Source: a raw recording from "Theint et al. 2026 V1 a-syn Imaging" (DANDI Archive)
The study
Thy1-jRGECO1a mice were injected in primary visual cortex (V1) with alpha-synuclein pre-formed fibrils, which seed aggregates, or a control solution, then imaged awake through a cranial window over the following months. The authors ask how cortical alpha-synuclein pathology affects spontaneous and visually evoked activity.

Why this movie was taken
It samples activity during visual stimulation. Awake, head-fixed male mouse 123, 7 months after injection (fibrils or control not stated), upper layers of V1, 58 µm deep. Two-photon imaging of jRGECO1a, a red calcium indicator that brightens in neurons and their processes when they fire; it does not report aggregates. Left: fluorescence. Right: dF/F against each pixel's 30th percentile in this clip, black 0% to white +60%; faint flickering grain is photon noise. By protocol, gratings in one of 8 directions were shown to the opposite eye for 1 s, with 3 s of gray between; onset times and directions are not in the file. 150 frames, 0 to 59.6 s, each averaging 4 raw frames (10 Hz), so about 0.4 s apart; pixels 1.1 µm. Frames were rigidly aligned, smoothed and trimmed; motion in depth and any bleaching are uncorrected. It is an excerpt (raw frames 510-1109 of 1500).

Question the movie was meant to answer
Does calcium activity in this field change while gratings are shown, and if so where and when?

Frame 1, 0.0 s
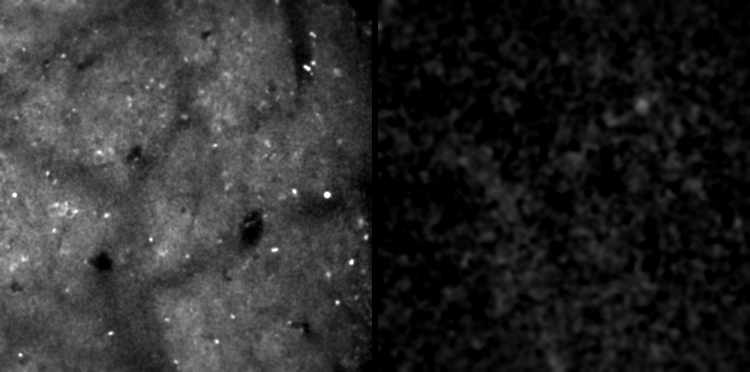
At 58 µm this plane probably lies in layer 1 of V1 or close to its lower border, where apical tuft dendrites of deeper pyramidal cells intermingle with long-range and local axons. In Thy1 lines the indicator is expressed mainly by excitatory pyramidal neurons, and here jRGECO1a fills a fine-grained neuropil. A few ring-shaped profiles about 10 µm across, including touching rings in the brightest cluster, could be small cell bodies with dark nuclei. Blood vessels, which lack indicator, probably account for the dark round holes and elongated gap, and those nearer the surface may cast the broad dim bands. The sharp bright puncta fit indicator accumulated in lysosomes, known in these lines [PMC6181368], or autofluorescent lipofuscin; they cannot be read as alpha-synuclein.

When neurons fire, calcium enters through voltage-gated channels, and in tufts also through NMDA receptors and dendritic spikes. jRGECO1a then brightens within tens of milliseconds and, in V1 of Thy1 lines, loses half its signal in about 110–180 ms [PMC6181368]. A grating should drive neurons tuned to its direction, while locomotion and arousal can change activity without a stimulus. The recording asks whether such responses appear here, 7 months after injection.

At present the network is near its baseline. dF/F is low and patchy, with only a faint diffuse rise in central neuropil and one weak small spot toward the elongated vessel, neither clearly above noise in a single frame.

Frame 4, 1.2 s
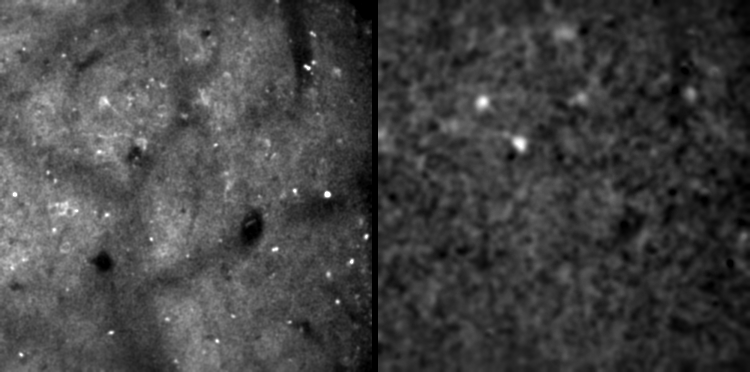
A few neuronal elements have become active, and the surrounding neuropil has brightened with them. An element at the right edge flashes first, at 0.4 s, and is already fading by 0.8 s. Two compact structures about 60 µm apart, the lower one beside a small vessel, are then clearly brighter. The upper one holds its signal at 1.2 s while the lower one rises further, which fits calcium entry during repeated spikes or a dendritic plateau better than photon noise. The upper structure sends a thin process toward the lower one, and the lower has a short tail, so they could be branch points of apical tufts or small superficial cell bodies with dendrites. Near-synchrony could mean shared input or branches of one neuron.

By 1.2 s jRGECO1a has also risen by about 13% across the neuropil of the whole field, probably reflecting many unresolved dendrites and axons. A grating could drive this, but so could arousal or locomotion. The steady puncta do not gain contrast, so a change of focus or illumination is a poor explanation; one rise without an onset time cannot separate the others.

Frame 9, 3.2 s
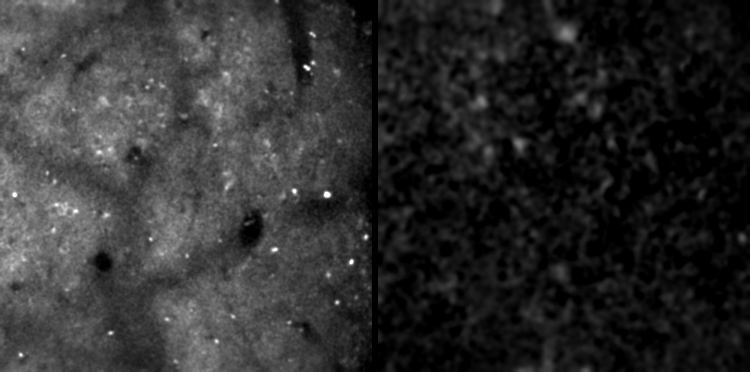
A brief, shared bout of activity passes through this patch of V1 and subsides. It recruits different elements in sequence: as the first two stay active, a third, to their right, peaks at 1.6 s. In the same frame a dendrite just above the large vessel lights up along a thick segment and several thin branches, staying bright at 2.0 s. That shape strongly suggests an apical trunk splitting into its tuft. Calcium entering trunk and branches within one 0.4 s sample fits back-propagating spikes or a dendritic calcium spike, though the sampling cannot show where it began. Another element at the upper edge is bright from 2.0 to 2.8 s.

Neuropil peaks about 15% above baseline at 1.6 s and is back to 3% by 3.2 s, when only the first pair still glows at about half its peak. jRGECO1a decays quickly, so those two neurons probably kept spiking at a lower rate after the rest had stopped. Steady puncta, vessels and in-plane position make a depth shift less likely. The roughly 1–1.5 s bout would suit a grating, but arousal remains possible without onset times.

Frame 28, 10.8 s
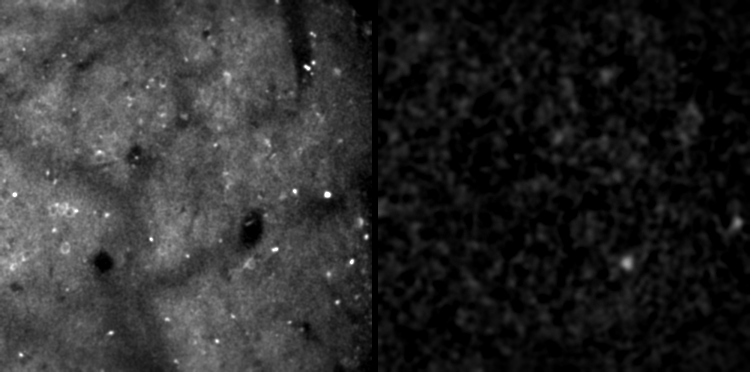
The network drops to sparse, staggered activity, broken by a second shared rise and several strong single-neuron events. The element beside the small vessel fires again around 4.0–4.4 and 5.6 s, and the upper-edge one returns from 3.6 to 4.8 s. Neuropil climbs to about 8% above baseline at 5.2 s, half the size of the first bout.

At 6.8 s, in quiet neuropil, the upper-left element fires strongly and two thin processes fill with calcium, one descending toward the small vessel. The element beside that vessel stays silent, so the first pair are probably two neurons rather than branches of one. The trunk above the large vessel brightens with its branches in the same sample. A rounded element with a thin side process then peaks at 7.6 s, with a spot beneath the large vessel. At 9.2–9.6 s a compact element by a small vessel near the upper edge is brightest, and the trunk briefly joins it. By 10.8 s the spot beneath the large vessel and the right-edge element lead.

Neuropil peaks at 1.6, 5.2 and 9.6 s hint at the protocol's 4 s cycle, although the third is only about 4%.

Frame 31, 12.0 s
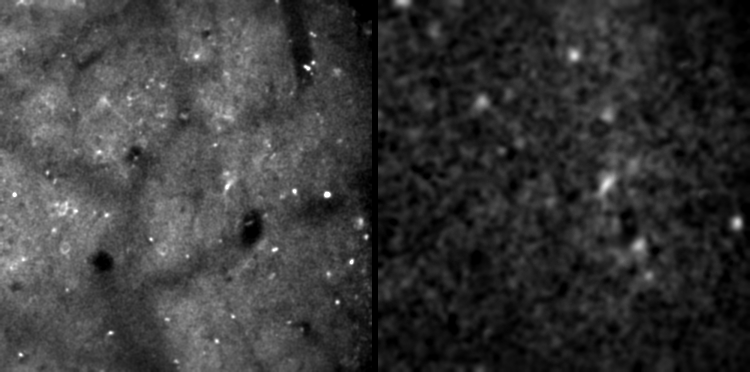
The network shifts from near quiet into another shared bout, in which some neurons are strongly active while much of the neuropil rises more weakly. The spot beneath the large vessel has faded by 11.2 s. By 11.6 s a separate element closer to that vessel is bright, along with the trunk above it and its thin branches, the same dendrite that was active at 1.6 and 6.8 s. By 12.0 s the branches have faded while the thick part stays bright, perhaps because fine branches clear calcium faster. The upper-left element and several compact ones farther up have now joined, and the right-edge element has brightened throughout. This stagger suggests different neurons recruited over about 0.8 s.

Neuropil climbs from 2% to 8% between 10.8 and 12.0 s. In the fluorescence, vessel lumens gain only about a fifth as much light as bright neuropil, arguing against stray screen light. The bout arrives 2–2.4 s after the 9.6 s rise, so it does not follow the 4 s spacing. Spontaneous or arousal-related input therefore remains plausible here.

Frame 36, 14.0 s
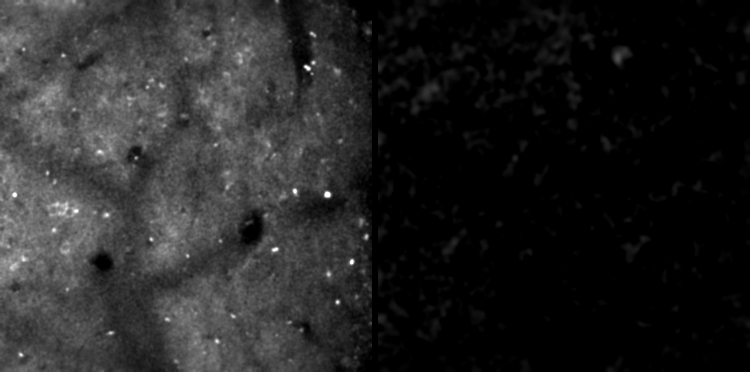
The shared bout winds down in two steps, and a smaller group of neurons fires as it fades. The trunk above the large vessel is still bright at 12.4 s, weak at 12.8 s and gone by 13.2 s, as expected once spiking stops. By then three compact elements farther up have brightened, the leftmost having already been active at 12.0 s; one of them resolves as a ring, so it may be a small cell body. At 13.6 s the element beside the small vessel lights too, with a faint thin process running toward the leftmost one. That process follows the path that filled from the upper-left element at 6.8 s, so it probably belongs to it, and shared input explains the pair better than one neuron.

Neuropil rises to about 6% at 13.2 s, 3.6 s after the 9.6 s rise, so it fits the 4 s spacing. At 14.0 s most of the field drops about 3% below its baseline within one sample, beginning on the right side at 13.6 s. Puncta keep their contrast and vessels their outlines, so focus loss is a weak explanation; a brief pause in ongoing neuropil activity is plausible, since jRGECO1a can decay this fast.

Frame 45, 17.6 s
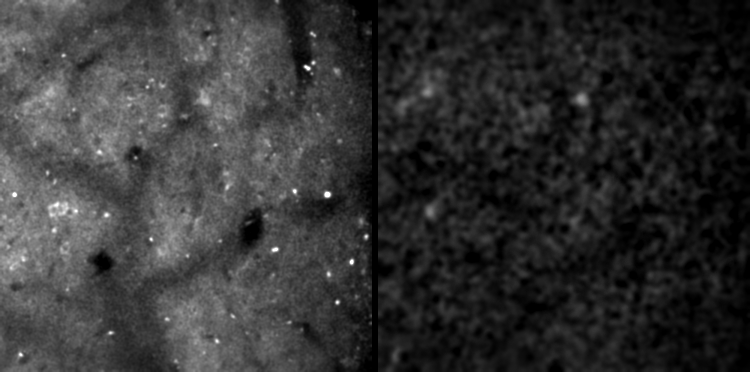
The network recovers from the field-wide dip, first through a few separate neurons and then through a broader rise. The strongest event comes at 14.8 s: the element beside the small vessel fires and fills a long thin process running left for about 60 µm, while the upper-left element stays silent. It outlines a ring-like body with its own process, so it is probably a separate neuron. Activity at the upper edge and the right-edge element join in the same sample.

Neuropil returns from 14.8 s, first on the upper right, while the upper left lags until after 16.8 s. The recovery rules out bleaching or lasting silencing. The right-edge element fires again with another near the elongated vessel; both peak at 16.4 s, weaken at 16.8 s and are gone by 17.6 s, like short spike bursts. A third, below the large vessel, follows similarly.

At 17.6 s three other elements are active as neuropil rises almost everywhere, to about 6%; one, next to the bright puncta cluster, was already active at 16.0 s. Rises near 1.6, 5.2, 9.6, 13.2 and 17.6 s now make a 4 s rhythm more credible, though the 12.0 s bout lies outside it.

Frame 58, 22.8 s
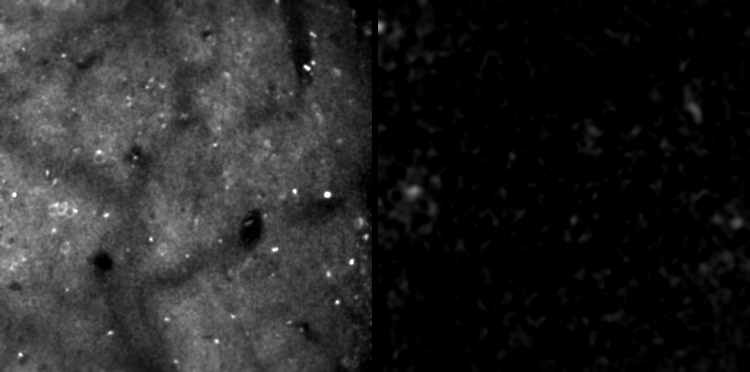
The shared rise ends within 0.8 s, and V1 returns to sparse activity. By 18.4 s the diffuse neuropil signal has collapsed while the upper-left corner element stays bright, so its neuron probably keeps spiking after the population stops. A faint branching process above the large vessel may be another tuft. Neuropil flickers up once more at 18.8 s, and by 19.2 s nearly everything is quiet.

At 20.0 s weak neuropil activity returns, mainly in the lower field, as the right-edge element brightens. A broader rise follows, reaching about 4% at 21.6 s, when the element in the puncta cluster peaks strongly. It is still active at 22.0 s as the corner element rejoins it, suggesting recurrent bursts with partly shared drive. A short dendritic segment beneath the elongated vessel peaks at 22.0 s and fades by 22.8 s.

The 21.6 s peak falls 4 s after that at 17.6 s, so it continues the rhythm a repeated grating would give. Neuropil then drops about 2% below baseline by 22.8 s, and a spot brightens beside the cluster. Puncta hold their contrast, so this dip resembles a pause after the rise more than a shift of focus.

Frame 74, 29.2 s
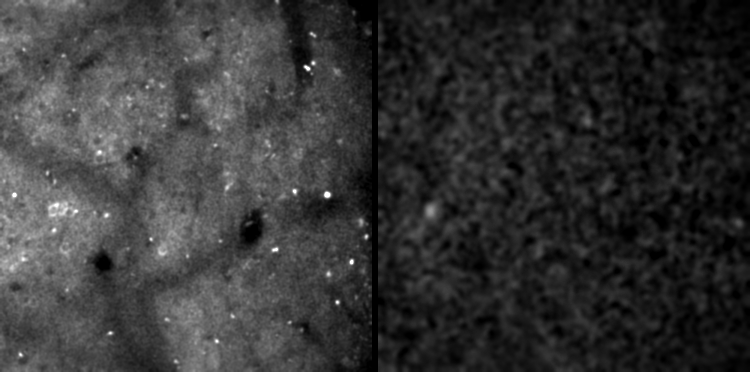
One neuron above the center of the field fires two brief, strong calcium events. By 24.0 s it is among the brightest responses so far, with a thin process leading away and weaker activity nearby. Only a faint remnant is left at 24.8 s, yet at 25.6 s it is as bright as before and gone again within one sample. Two short bursts 1.6 s apart, each cleared quickly, fit spike bursts or dendritic spikes rather than sustained firing. The body is probably a small superficial cell body or a dendritic branch point.

Other activity is sparse. The upper-left element, weakly active from 24.8 s, is strongest at 26.8 s and fades as two others brighten above the large vessel at 27.2 s. At 28.4–28.8 s a cell to the left of that vessel is active, and at 29.2 s the one in the puncta cluster fires again.

Neuropil rises to about 4% at 24.0 and again at 25.6 s, falls below baseline at 26.4 s, and rises evenly to 7% at 29.2 s. Puncta gain no contrast then, so brighter illumination is unlikely. The 25.6 and 29.2 s rises fit the 4 s rhythm; the 24.0 s event does not.

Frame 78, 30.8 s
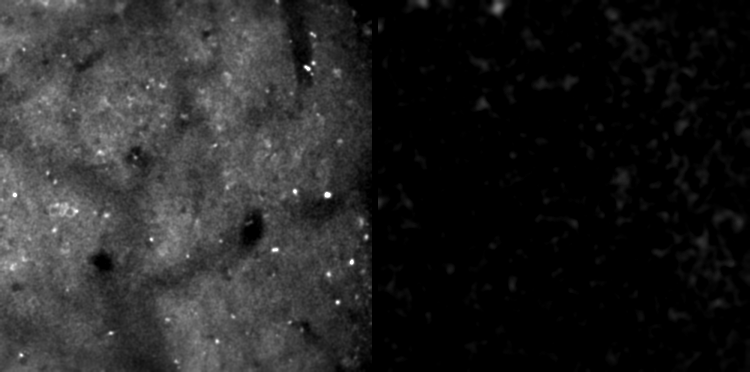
A few neurons fire in turn as the shared rise fades, and then most of the neuropil falls briefly below its baseline. The cell in the puncta cluster stays active through 29.6 s, weakens at 30.0 s and is gone by 30.4 s, as expected when spiking stops and jRGECO1a decays. Meanwhile the element beside the small vessel turns on at 29.6 s and is strongest at 30.4 s. Others flare near the upper edge from 30.0 s, and one remains bright at 30.8 s, so these neurons do not share one onset.

Neuropil falls first on the right by 30.0 s, then nearly everywhere, to about 3% below baseline at 30.8 s, lowest on the left. The vessel-side element vanishes within one sample of its peak, which is within reach of this indicator's 110–180 ms half-decay [PMC6181368]. Puncta become dimmer only by as much as the neuropil around them, so they keep their contrast. A depth shift should change them individually, which makes a brief pause in ongoing activity the more likely cause. The dip follows the 29.2 s rise much as earlier dips followed theirs.

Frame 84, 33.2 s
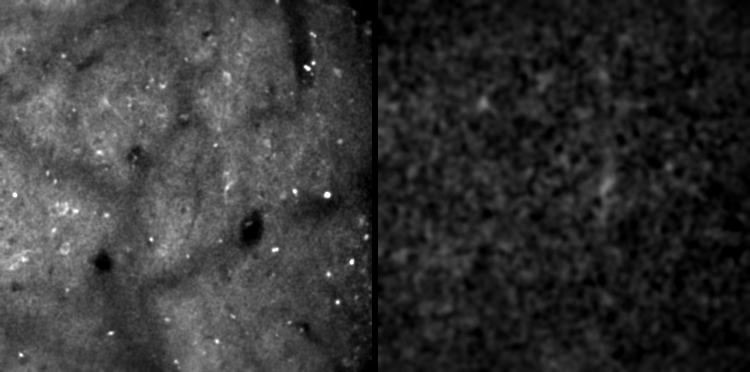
The field recovers from its dip while a local group of neurons fires, so this bout is more clustered than the broad shared rises. By 31.6 s most neuropil has returned within about a second, too fast for bleaching. By 32.0 s three compact elements between the field center and the elongated vessel are strongly active, with thin processes below them, and two weaker ones lie to their left. The uppermost is the cell that fired at 24.0 and 25.6 s. Most fade by 32.4 s, but one of the left pair peaks at 32.8 s with a thin process trailing from it, so the group shares a window without one common onset. The trunk above the large vessel, active at 1.6, 6.8 and 11.6 s, brightens again at 33.2 s.

Some active bodies look like rings about 10 µm across with dimmer centers, suggesting indicator excluded from nuclei, so they may be small superficial cell bodies.

Neuropil dips again at 32.4 s, then rises evenly to about 6% by 33.2 s, 4 s after the 29.2 s rise. This fits the protocol's cycle, whereas the local group fired more than a second earlier and may have had its own input.

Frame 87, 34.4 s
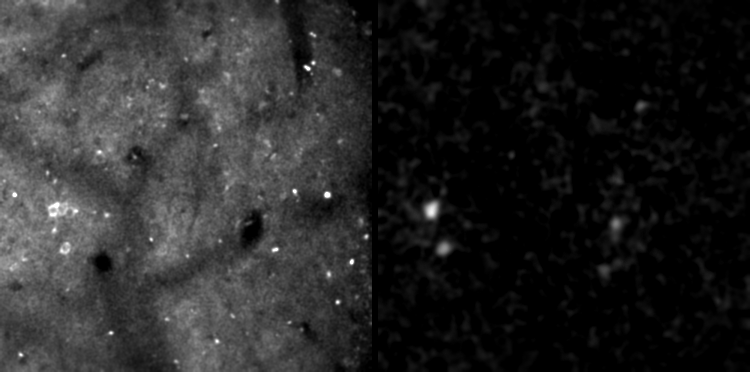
Two neighboring cells in the lower left fire in sequence as the shared neuropil rise fades. Both are rings with dark centers that were already in view, about 45 µm apart. The lower one, below the bright puncta cluster, brightens first, by nearly 40% at 34.0 s. It then weakens slightly as its neighbor in the cluster climbs by about 50% at 34.4 s. Their outlines stay equally sharp while their brightness changes, and the rest of the fine structure keeps its contrast, so calcium entry explains them better than movement into focus. The ring shape suggests superficial cell bodies with indicator excluded from the nucleus. The stagger shows that they do not share one onset.

Neuropil falls from 33.6 s and is about 1% below baseline by 34.4 s, and the trunk above the large vessel fades by 34.0 s. Both follow the 33.2 s rise as fading calcium would. The whole rise and fall lasts a little over a second, similar to the earlier bouts spaced about 4 s apart, so a grating response is a reasonable reading of the neuropil. The two cells fire after it and need not be part of it.

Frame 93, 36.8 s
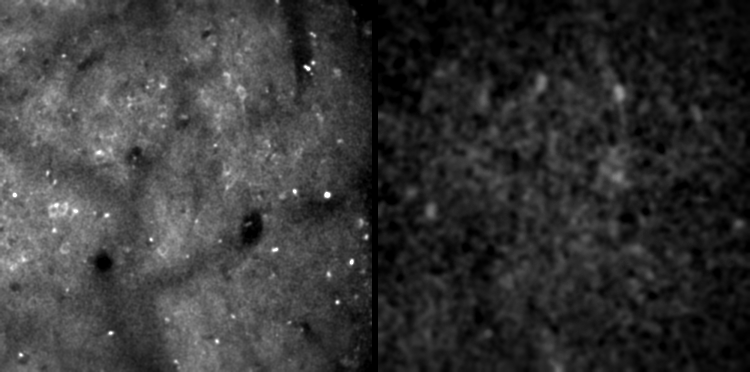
The puncta-cluster cell completes a strong calcium event, the neuropil then falls well below its baseline, and a broad rise follows. The cell peaks at 34.8 s just as its lower neighbor fades. Its signal then falls over about a second, slower than jRGECO1a alone would decay, so spiking probably tapered off. It reappears weakly with the whole field at 36.4 s.

Neuropil loses 6% at 35.2 s and 9% at 36.0 s, then climbs to 4% above baseline within one sample, with the upper left lagging. The puncta keep their contrast in these dips and fine structure stays sharp. That argues against a depth shift, which alters small structures individually, and favors a brief lull in ongoing neuropil activity. At 36.4 s a ring-like cell between field center and elongated vessel is active, with a thin process descending toward a sharply branched dendrite. By 36.8 s those branches blur into a patch while the cell stays bright.

The rise reaches about 7% at 36.8 s, roughly 4 s after the 33.2 s peak. It fits the recurring cycle, although it also follows an unusually deep dip.

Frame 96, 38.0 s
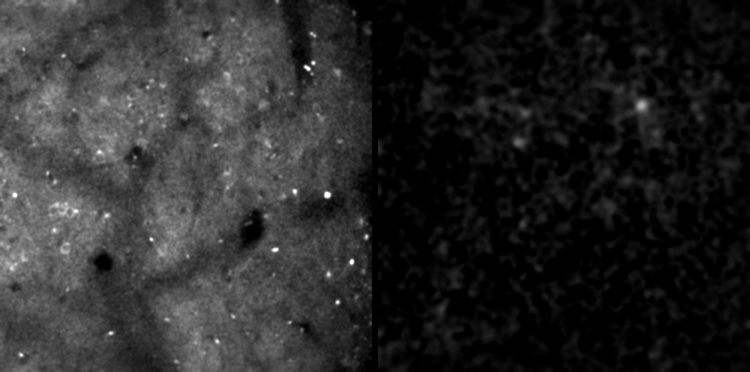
Individual neurons stay active in turn as the broad rise ends. The ring-like cell above the branched dendrite weakens by 37.2 s and the branch patch is gone, as expected once calcium clears. Meanwhile the element beside the small vessel turns on and persists through 38.0 s, so it is not noise. At 37.6 s a neighbor about 40 µm above it lights up with short branches and a faint link between them. This neighbor is the ring-shaped body seen at 13.2 s, so two nearby neurons with shared input are at least as likely as one branching neuron.

Neuropil is evenly raised by about 7% at 37.2 s, falls first in the lower field, and is back near baseline by 38.0 s. A compact element near the elongated vessel, with a thin side process, brightens at 38.0 s. It showed the same shape when it fired at 7.6 s, so it is probably firing again rather than entering focus.

The 36.8–37.2 s plateau lies 4 s after the 33.2 s rise, like the rises at 29.2 and 33.2 s before it. A response to successive gratings is becoming the simplest account, with arousal still possible.

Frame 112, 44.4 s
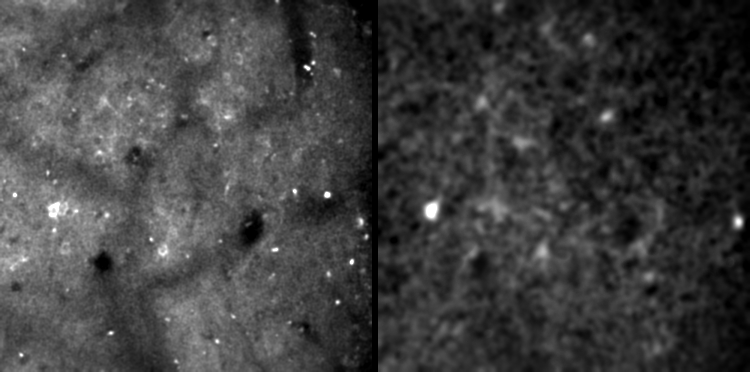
The neuropil swings through two deep lulls and two broad rises while individual neurons fire one after another. It drops to 8–9% below baseline at 38.4–38.8 s, the deepest yet. Even so, a ring-shaped cell near the elongated vessel lights up at 38.8 s and is strongly active at 39.2 s, with a weaker element just below it. It is probably a small superficial cell body, and its firing in the lull shows that the field is not simply dimmed. By 40.0 s both have faded and the upper-left element lights up with two thin, diverging processes, one descending toward the small vessel. This tent-like shape suggests a small cell body with dendrites or a branch point; its signal tapers off by 42.0 s.

At 41.6 s neuropil rises about 5% as a chain of cells across the upper field fires, led by the one active at 9.2–9.6 s. This continues the 4 s rhythm. Another lull of 6–7% follows at 42.4–42.8 s, again with puncta keeping their contrast.

By 44.4 s neuropil is up about 11%, and the puncta-cluster cell and right-edge element are far brighter than their surroundings. This rise peaks about a second early for the rhythm, so arousal may contribute.

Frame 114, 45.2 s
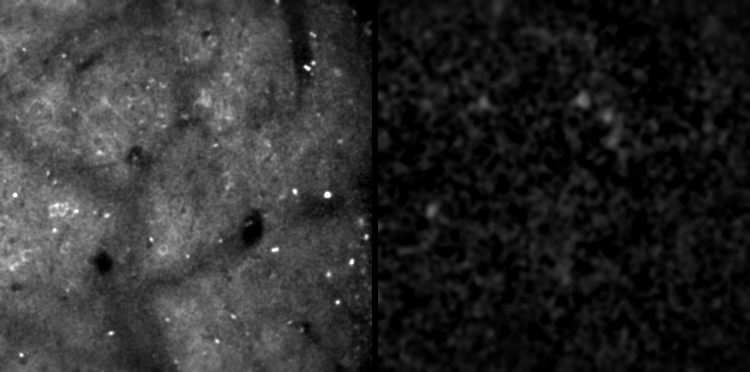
The broad rise fades first, while the puncta-cluster cell stays active longer, so this neuron probably had its own spike burst on top of any shared drive. By 44.8 s neuropil has fallen by half and the right-edge element is weaker, but the cluster cell is still strongly bright, with a short process at its upper edge. It is only faint by 45.2 s, a decline that fits calcium clearance and jRGECO1a decay after firing stops.

Activity in the upper field is staggered. A compact element near the top, which led the 41.6 s chain, is stronger at 44.8 s and gone by 45.2 s, when another appears beside the one that had been active since 44.4 s. That newcomer is the third element of the first bout, which also fired near 17.6 and 41.6 s.

At 45.2 s neuropil is still about 3% above baseline and fine structure is unchanged, so nothing here calls for a shift in depth. The rise ends about when the rhythm would have it peak. This cycle therefore came early or was led by something other than a grating, which weakens the case for strict locking without removing it.

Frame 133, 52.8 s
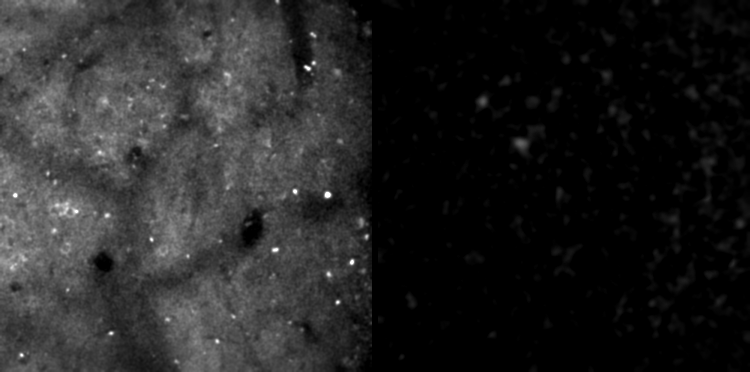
V1 continues with small, staggered groups of active neurons, set in neuropil that keeps rising and falling. At 46.4–46.8 s neuropil climbs to about 6%. A patch above the small vessel brightens, several compact elements toward the elongated vessel join, and the puncta-cluster and right-edge elements fire. A rounded element above the large vessel peaks at 47.2 s and is active again at 48.4–48.8 s although the surrounding neuropil changes, so this neuron probably fires itself. In the upper right, one element bright at 45.2 s is bright again at 46.4, 48.8 and 51.6 s, which suggests repeated bursts. The puncta-cluster cell's lower neighbor is weakly active at 47.6 s.

At 49.2 s neuropil rises evenly to about 7%, and four neurons of the upper field fire together: the upper-left and vessel-side elements, the ring above the latter and the third element of the first bout. This is 12 s after the 37.2 s rise and fits the 4 s rhythm well. Another rise of about 5% at 51.6–52.0 s comes early. Lulls follow both, at 50.0–50.8 s and at 52.8 s, when the vessel-side and upper-left elements still stand out, as neurons firing in a quiet field would.

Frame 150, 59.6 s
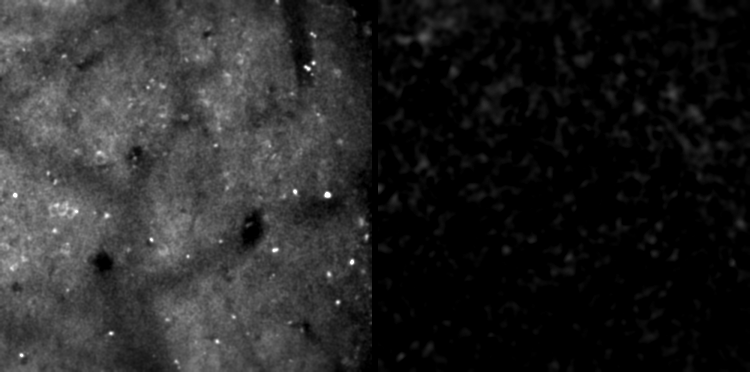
V1 produces another bout of staggered firing, in which individual neurons start and stop on their own schedules before the field goes quiet. Neuropil is 5% below baseline at 54.0 s and recovers by 54.8 s, with the puncta-cluster cell active until 56.8 s. By 56.0 s neuropil is raised broadly, two compact elements near the elongated vessel are bright, and the upper-left element again fills its thin process toward the small vessel. By 57.2 s one of the pair stays active while its neighbor fades, and the element above them peaks. At 57.6 s the ring above the vessel-side element fires strongly, with that element only faintly active.

Neuropil then falls by about 11% within one sample at 58.0 s, least in the upper left. At 58.4 s a group with a short process fires just beside the cells of 32.0 s. All are gone by 59.6 s.

One expected rise, near 53.6 s, is missing, while that at 56.8 s is on time. Over the whole clip, neuropil is nonetheless highest at the same point of a 4 s cycle and lowest about a second later, more regularly than chance would give. That makes a grating-linked response probable, though unproven without onset times.

